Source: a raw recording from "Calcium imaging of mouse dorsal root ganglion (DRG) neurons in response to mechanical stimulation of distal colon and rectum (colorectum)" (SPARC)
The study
The authors keep the mouse distal colon and rectum (colorectum) connected to its DRGs ex vivo in warm Krebs solution, apply mechanical and then chemical stimuli to the gut, and image the ganglia to see which sensory neurons respond and where they lie.

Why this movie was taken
It is one of many recordings made to survey colorectal sensory neurons across thoracolumbar and lumbosacral ganglia; it was not chosen for what it shows. It films a T12 ganglion of a female mouse, 21.7 weeks, zymosan group (not explained in the record). VGLUT2 sensory neurons express GCaMP6f (brighter when calcium rises); only a small share of a ganglion's neurons serve the colon. From the file name, the stimulus is probably graded distension (steps from 15 to 60 mmHg); onset times are not recorded. Top: widefield fluorescence, reduced in size. Bottom: same field, aligned, each spot's rise over baseline relative to its surroundings (black none, white 4%), lightly smoothed; field-wide changes are hidden, and movement, focus shifts or debris can also light it up. 175 frames, 0 to 34.8 s, about 0.2 s apart; one in 12 kept, so brief events can be missed. Scale unknown.

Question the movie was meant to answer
Do any neurons in this ganglion change calcium during the recording, and if so where and when?

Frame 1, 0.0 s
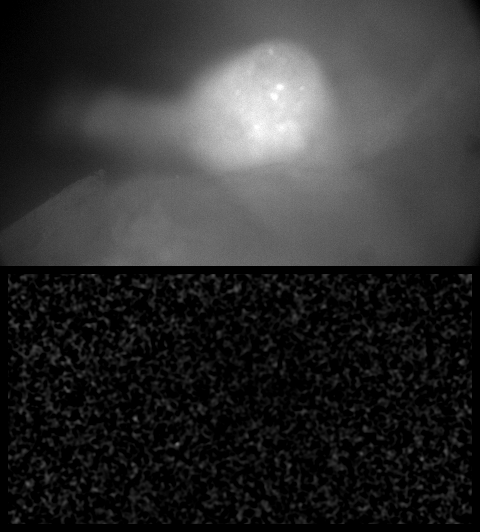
The T12 dorsal root ganglion holds the cell bodies of sensory neurons, each sending one axon branch to the periphery and one to the spinal cord. A few of these neurons reach the colorectum, where stretch opens mechanosensitive channels in their endings. The resulting spikes travel along the axon, and those that invade the soma open voltage-gated calcium channels there; GCaMP6f in VGLUT2 neurons reports that calcium. The experiment probably distends the gut in steps to find which somata respond, and zymosan, which in other studies is used to sensitise colorectal afferents, may have altered their thresholds.

At the start, the ganglion appears as a bright, rounded swelling, with a blurred, dimmer trunk leaving one end that is probably its nerve or root. Most somata merge into a diffuse glow, partly because widefield light mixes cells at different depths, but a handful stand out in the middle and lower part of the ganglion. Their steady brightness could mean high resting calcium, strong GCaMP expression or autofluorescence, so it does not show that they are firing. No neuron shows a local calcium rise: the faint speckle in the change map is no stronger over the ganglion than over surrounding tissue, as expected from noise. The ganglion therefore looks locally quiet, though whether the stimulus has begun is unknown.

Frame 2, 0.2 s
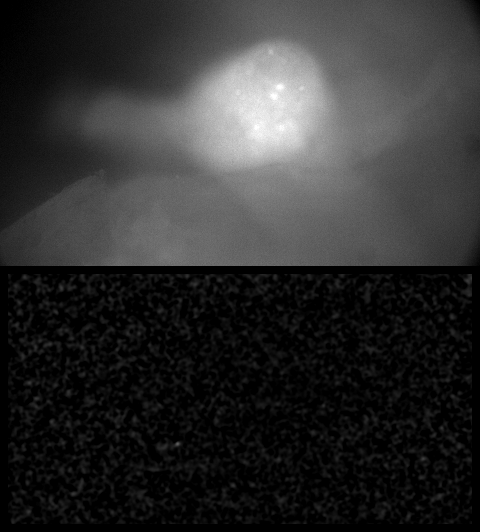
The ganglion's neurons remain locally quiet over this fifth of a second. The somata that stood out at the start keep their positions and relative brightness, and none gains a matching signal in the change map, where the speckle over the ganglion has if anything become weaker. An interval this short is still informative: GCaMP6f in other neurons rises within tens to hundreds of milliseconds of a spike burst, so a strong burst now would probably have begun to show. A few spikes, or a deep soma blurred by the tissue above, could still be missed.

The one spot that persists from the first frame lies outside the ganglion, on a small speck in the tissue beside it near the trunk. It is probably debris or slight tissue movement rather than a sensory neuron. Either distension has not begun, or it has not yet recruited a visible T12 neuron.

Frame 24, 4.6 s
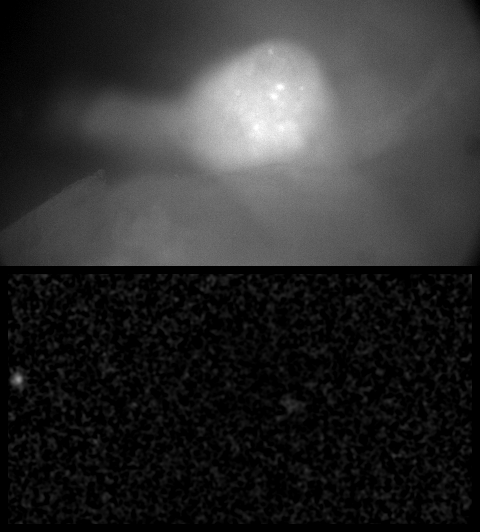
A first candidate for neuronal activity now appears inside the ganglion: a faint, diffuse rise in GCaMP signal in its lower part, on the side away from the trunk and beside the cluster of bright somata. It is absent at 3.8 s, emerges at 4.0 to 4.2 s and holds its place through 4.6 s, at roughly 1% over its surroundings. A spike burst letting calcium into a soma could produce a rise this fast, and several successive frames at one site make random noise unlikely. The patch is broad and soft-edged, so it is probably a deeper neuron blurred by overlying tissue, or a few neighbours. The neighbouring bright somata do not brighten with it. Whether gut stretch drives it is unknown.

The stronger spot beyond the trunk's blurred end begins slightly later, in dim surroundings where little light makes a large percentage change, and is probably drifting debris. Another brief spot, at about 1.8 s in the dark beside the junction of trunk and ganglion, is probably the same kind of event. The earlier speck beside the ganglion faded by 1.0 s, supporting a non-neuronal origin.

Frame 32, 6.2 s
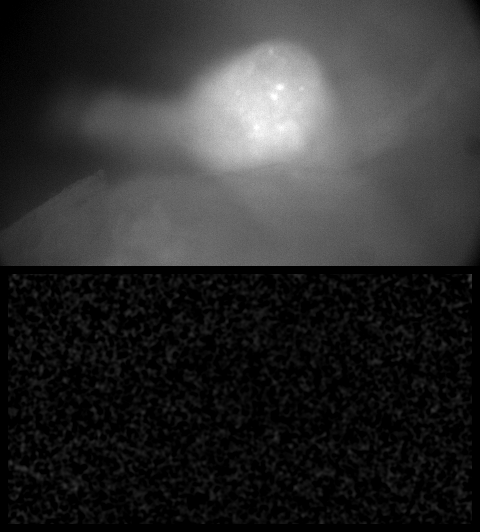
The candidate neuron in the lower ganglion has returned to baseline: its GCaMP rise holds at 4.8 to 5.0 s, weakens at 5.2 s, is lost in the noise by 5.4 s and has not recurred by 6.2 s. The whole event therefore lasted a little over a second. A few spikes could produce this, because calcium is soon buffered and pumped out; in another colorectal preparation, GCaMP6f in DRG somata followed single spikes at up to 4 per second (PMC6513768). Prolonged firing is unlikely here, since it would have held the signal up.

The spot beyond the trunk, probably debris, appeared after the patch and was gone by 5.0 s, before the patch faded. The two therefore do not share a time course, and the ganglion does not visibly move, so a common tissue or focus shift is a poor explanation. One small event still leaves the neuron unconfirmed. The other bright somata show no local rise, so no visible T12 neuron is responding in a sustained way.

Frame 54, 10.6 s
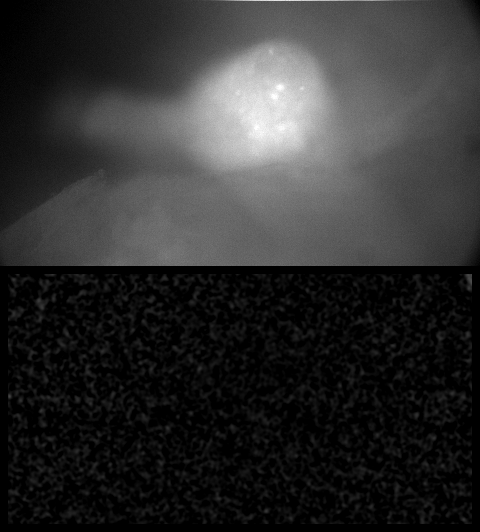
The ganglion's neurons stay locally quiet for these 4.4 s. The bright somata keep their places and relative brightness, and the change map over them holds only speckle that shifts from moment to moment and is no stronger than over the surrounding tissue. The lower-ganglion patch seen at 4.6 s does not return, so it remains a single weak event. Repeated firing by that neuron would have strengthened the case for activity, but silence does not rule out one short burst.

This quiet stretch has several possible explanations: distension may not have started, its pressure may still be below the threshold of any colonic neuron here, or this part of T12 may hold few such neurons. A strong, sustained response in a superficial soma would probably have shown, because DRG somata often clear large calcium loads over seconds. Isolated spikes, deep somata, or a rise shared across the whole field could still be missed.

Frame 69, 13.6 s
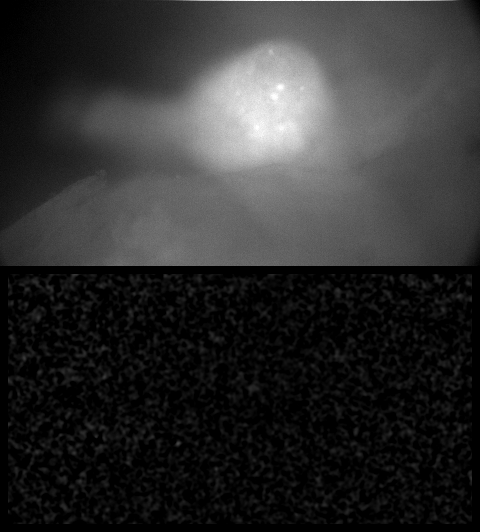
The ganglion's neurons remain without a convincing calcium response. A very faint patch appears at about 13.4 s and is still there at 13.6 s, beside the lower group of bright somata and nearer the trunk than the 4.6 s candidate, so it is a different site rather than the same cell firing again. It only just exceeds the surrounding speckle. A few spikes in one soma, especially one lying out of focus, could produce so small a signal, but so could noise. The ganglion's fine texture is no softer than before, so a focus shift has no independent support. Only persistence or a return to this site in later frames would favour a neuron.

A small speck in the tissue beside the ganglion flickers at the same place near 11.6 and 13.6 s, outside any visible soma, so it is probably debris or tissue motion. If distension is under way, it has not yet driven strong, sustained firing in a visible T12 neuron.

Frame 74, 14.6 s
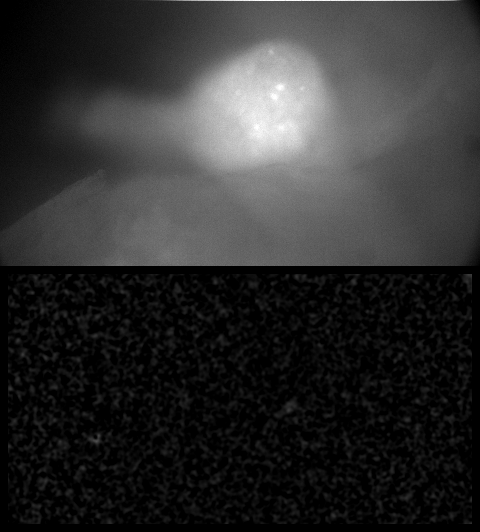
The lower-ganglion candidate is active again, which makes it more likely to be a real neuron. A faint, somewhat elongated GCaMP rise emerges at about 14.4 s and strengthens by 14.6 s, in the lower ganglion on the side away from the trunk and at the same site as the 4.6 s event. Return to one place at a similar size favours a real source over random noise, and the speed would fit a few spikes letting calcium into a blurred, deeper soma.

A bright tip on the edge of the neighbouring tissue begins to flicker at 14.2 s, just before the ganglion patch, and its thin, curved signal is typical of a sharp edge shifting slightly. The same tip flickered just as clearly near 3 s and 7 s without lighting this site, however, and the ganglion itself has not shifted, so the coincidence is weak evidence against the neuron.

The separate 13.6 s patch faded within about half a second, so it gives no evidence of sustained firing.

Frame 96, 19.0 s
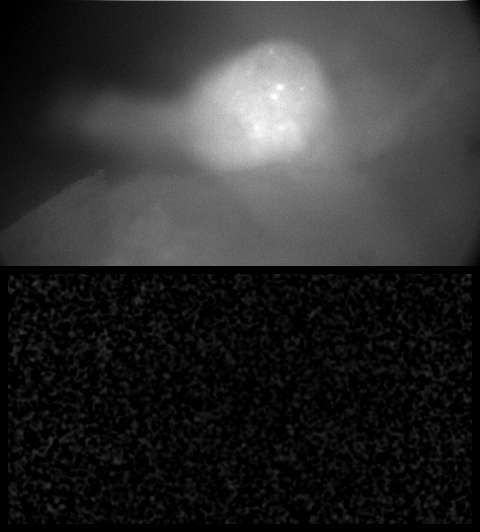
The lower-ganglion candidate is now probably a real neuron, because its GCaMP signal outlasts the movement signal beside it and then comes back. The patch holds a compact, blurred shape through 15.4 s, after the flicker on the neighbouring tissue edge has gone, weakens only slightly to about 16.4 s and is lost in the noise by 16.8 s. Some two seconds of raised calcium would fit a run of spikes into a large, probably deep soma, with the fall coming as influx stops and calcium is buffered and pumped out.

The same site rises again from about 17.4 to 18.2 s, at nearly the same strength and width, as expected if this one cell fires a second, shorter burst. A slow focus shift would be unlikely to switch on and off twice at one spot while the bright somata beside it stay unchanged. By 19.0 s the ganglion is locally quiet again. No other soma gives a clear response, so activity is sparse and intermittent, and its link to gut stretch remains unknown.

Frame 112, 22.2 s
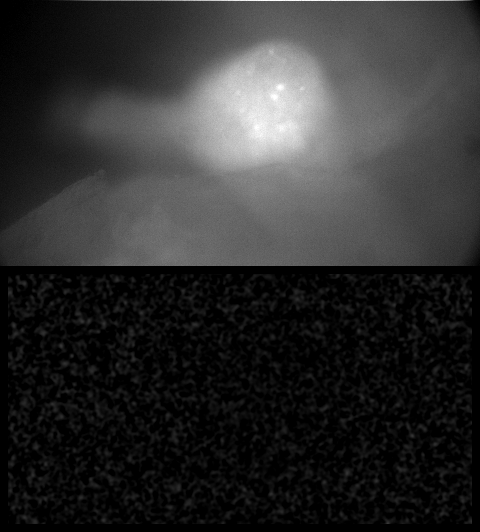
The lower-ganglion neuron fires again, briefly: its GCaMP signal reappears at the same site at about 20.0 s, peaks at 20.6 to 20.8 s and is back in the noise by about 21.4 s. A rise spread over roughly a second and seen in several successive frames, as strong as that cell's previous rises, makes chance noise unlikely. A short run of spikes admitting calcium into a large, out-of-focus soma would fit, with calcium cleared once they stop.

The tip on the neighbouring tissue edge also flickers, faintly at 20.0 s and more clearly near 21.0 to 21.2 s. It is weakest when the patch is near its peak, so the two signals do not follow a shared movement. By 22.2 s the ganglion is locally quiet, and its conspicuously bright somata have shown no rise. If the gut is being held distended, no visible T12 soma is answering with continuous firing; this cell answers, at most, in short bouts.

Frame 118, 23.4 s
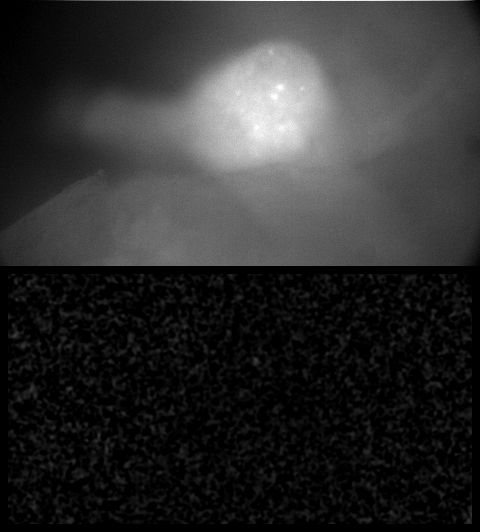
A second candidate neuron appears, this time in the middle of the ganglion, just trunkward of the pair of bright somata. Its GCaMP signal is absent at 22.2 s, emerges by about 22.6 s, is clearest at 23.0 to 23.2 s, at about 1.5% above its immediate surroundings, and is already weaker at 23.4 s. It holds one compact site over several successive frames, which noise rarely does. A small spike burst admitting calcium into one soma, shallower than the diffuse lower neuron, would probably look like this.

Two fainter, briefer rises accompany its start: one from 22.6 to 23.0 s beside the lower bright somata, at the site of the 13.6 s patch, and one near 22.6 s nearer the trunk. Each is too weak to count alone. Together they could mean that several afferents share an input, or that a slight focus shift touched several cells, although the ganglion neither moves nor blurs and its bright somata stay steady. The lower neuron does not recur, so it and the second candidate fire separately; neither can yet be tied to gut stretch.

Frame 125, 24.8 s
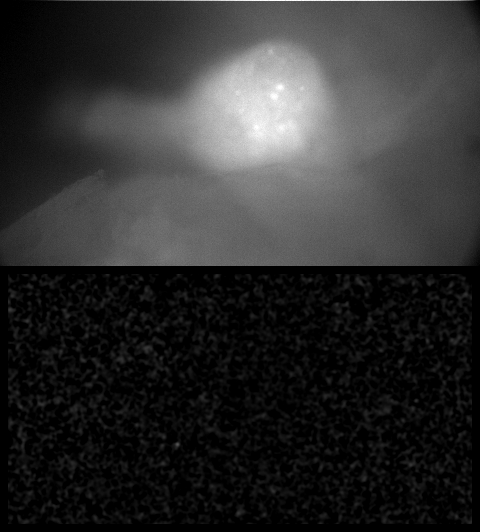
The second candidate neuron, in the middle of the ganglion, returns to baseline gradually. Its GCaMP signal falls to about half by 23.6 s, lingers as a faint remnant to about 24.2 s and is lost in the noise by 24.8 s, so the whole event lasted nearly two seconds. A quick rise followed by a slower fall would fit a small calcium load from a few spikes, then buffered and pumped out; a few more spikes could also have prolonged the tail. The lower neuron and the bright somata stay locally quiet.

The remaining changes lie outside the cell bodies. A diffuse glow beside the ganglion's shoulder, where the trunk joins, at 23.6 to 23.8 s and another along the trunk's margin at 24.6 to 24.8 s are probably noise or slight tissue movement in dim surroundings; axonal calcium is possible but unsupported. The sharp speck persisting from 24.4 s lies in the adjacent tissue and is probably debris. No visible soma shows the sustained rise that firing through a held distension would probably produce.

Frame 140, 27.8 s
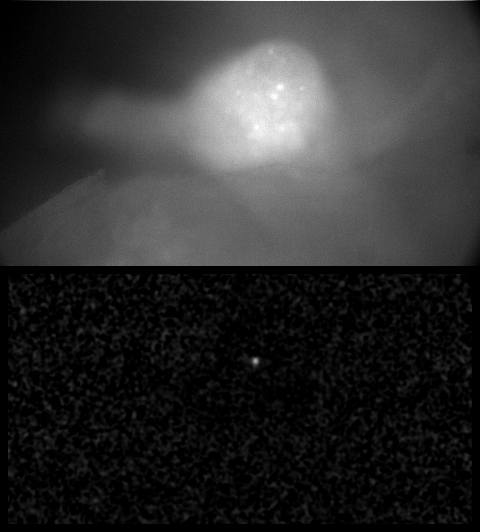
The second candidate neuron, in the middle of the ganglion just trunkward of the pair of bright somata, now gives the strongest and most convincing calcium response so far. Its GCaMP signal is absent at 25.0 s, barely rises from about 26.4 s, then jumps between 26.8 and 27.0 s to most of its final height. It reaches its full level, about 3% above the immediate surroundings, by 27.6 s. The jump probably reflects a sudden run of spikes invading the soma, each opening voltage-gated channels and adding calcium faster than it is cleared; the weak lead-in may be the first few spikes.

The signal is compact and rounded, as expected for one fairly superficial soma, and the neighbouring bright somata stay steady while it rises, so a shared movement is unlikely. It lies at the same site as the 23 s event, which makes that earlier, weaker event very probably real firing by this cell. The lower neuron stays quiet, so this one is being recruited alone. A rising distension pressure could cause this, but without onset times spontaneous firing remains possible.

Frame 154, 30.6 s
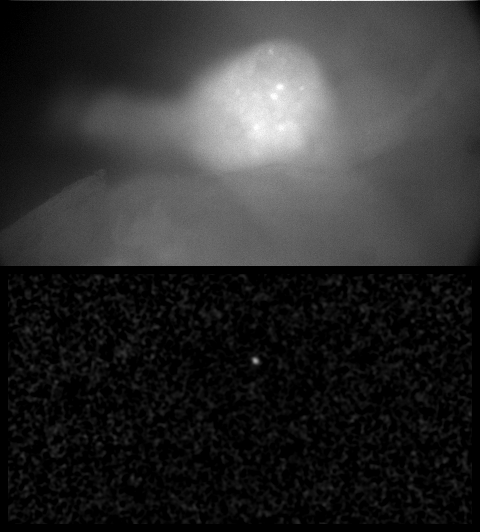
The second candidate neuron, in the middle of the ganglion, now holds its calcium high instead of climbing further. Its GCaMP signal stays compact, at one site and at roughly the 27.8 s level through 30.6 s. GCaMP6f releases calcium within a few hundred milliseconds in other neurons, so a plateau of nearly three seconds means that the soma's calcium itself has stayed raised. Probably the neuron keeps firing, with influx through voltage-gated channels about matching pumping and buffering; slow clearance after an earlier burst is possible, but should have produced some decline.

The tissue edge flickers briefly at 30.2 s without altering this signal, which further weakens a movement explanation, though a lasting local focus shift is not fully excluded. The other bright somata and the lower candidate stay quiet. Sustained firing in one cell would suit a slowly adapting stretch afferent during a held distension, but its colonic origin remains a guess.

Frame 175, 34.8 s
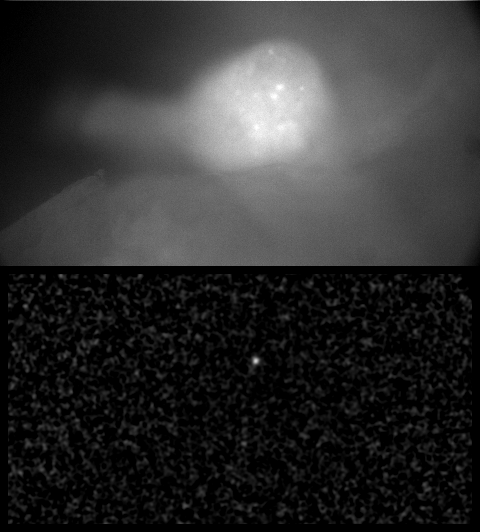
The second candidate neuron keeps its calcium raised until the recording ends. Its GCaMP signal stays compact and at one site from 30.6 to 34.8 s, making a plateau of about seven seconds, near 3% above its surroundings, with neither decay nor climb. The slightly brighter last frame is no exception, because the speckle everywhere also strengthens. Such a long hold makes leftover calcium from one burst less likely. Probably repeated spikes keep admitting calcium as fast as the soma removes it: in another colorectal DRG preparation GCaMP6f signals fused into a raised level when spikes came at 8 per second (PMC6513768). Out-of-focus light from surrounding cells may dilute a larger true rise. A lasting local focus shift is unlikely, since the neighbouring bright somata show no matching change.

This neuron therefore gives the most convincing response, while the lower one, which fired in short bouts earlier, stays quiet. Such sparse recruitment would fit the few colonic neurons in a ganglion, and a slowly adapting stretch afferent could fire this way. That same preparation was distended in steps of 5 s; if such steps were used here, the plateau would outlast one without following a pressure change. Without stimulus times or the signal's offset, neither its colonic origin nor its trigger can be established.

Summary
The T12 ganglion houses sensory neuron somata whose peripheral axons, in a small minority, reach the colorectum. Spikes from stretched endings can invade the soma and open voltage-gated calcium channels, and GCaMP6f reports that calcium.

Most of the ganglion stayed locally quiet throughout. A diffuse neuron in its lower part, probably a deep one, rose weakly four times at one site: at about 4.0 to 5.2, 14.4 to 16.4, 17.4 to 18.2 and 20.0 to 21.0 s, each time by roughly 1% and with the same blurred width. It then fell silent. A second neuron, in the middle of the ganglion just trunkward of the bright pair of somata, rose at about 22.6 s and decayed to baseline by about 24.4 s. Calcium rose again at this site from about 26.4 s, jumped between 26.8 and 27.0 s, and held near 3% above its surroundings from 27.6 s to the end at 34.8 s. Repeated spiking probably sustained this plateau. The conspicuously bright somata showed no rise, so the visible activity was sparse.

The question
Yes: very probably two neurons change their calcium. The stronger lies in the middle of the ganglion; its main response begins weakly near 26.4 s, jumps by 27.0 s and persists to 34.8 s, after a smaller event at 22.6 to 24.2 s. The quiet frame at 24.8 s against the compact signals at 27.8, 30.6 and 34.8 s shows this best. The second, in the lower ganglion, is weaker and blurred, but its four returns to one site, without matching movement of the ganglion, make a neuron the best explanation. Two other sites, one beside the lower bright somata (near 13.6 and 22.8 s) and one nearer the trunk (near 20.6 and 22.6 s), are too faint to count here. Clear transients appear at those two positions in other recordings of this ganglion, so they may be real cells seen weakly.

The movie answers where and when well for the strongest cell, less well for the rest. The offset is not recorded, and deep, weak or field-wide responses could be missed. Without stimulus times, it cannot show that gut distension caused any response.

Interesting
1. The two neurons took turns: the lower one fired in short bouts until about 21 s, and the middle one began at about 22.6 s and then held. Rising pressure could recruit a higher-threshold afferent as another falls silent, but independent spontaneous firing would look the same. The order is secure for these two cells; its cause is a guess. Repeated trials aligned to a pressure trace, with unstimulated controls, would test it.

2. Calcium held for about seven seconds without visible decay. Continued firing by a slowly adapting afferent could do this, but slow calcium clearance or release from internal stores could contribute. The plateau is secure; its cause is not. Distension steps in a related preparation lasted 5 s (PMC6513768), so a level hold this long would not follow single steps of that kind. Recording spikes from the soma or its axon during imaging, and filming past stimulus offset, would separate these explanations.

3. The responding neurons were not the conspicuously bright somata, which stayed locally quiet. Their brightness may reflect strong expression, high resting calcium or autofluorescence rather than firing. The mismatch is secure, its explanation a guess. Calcium-independent excitation, then a depolarising potassium challenge, would test whether those cells hold responsive GCaMP6f.

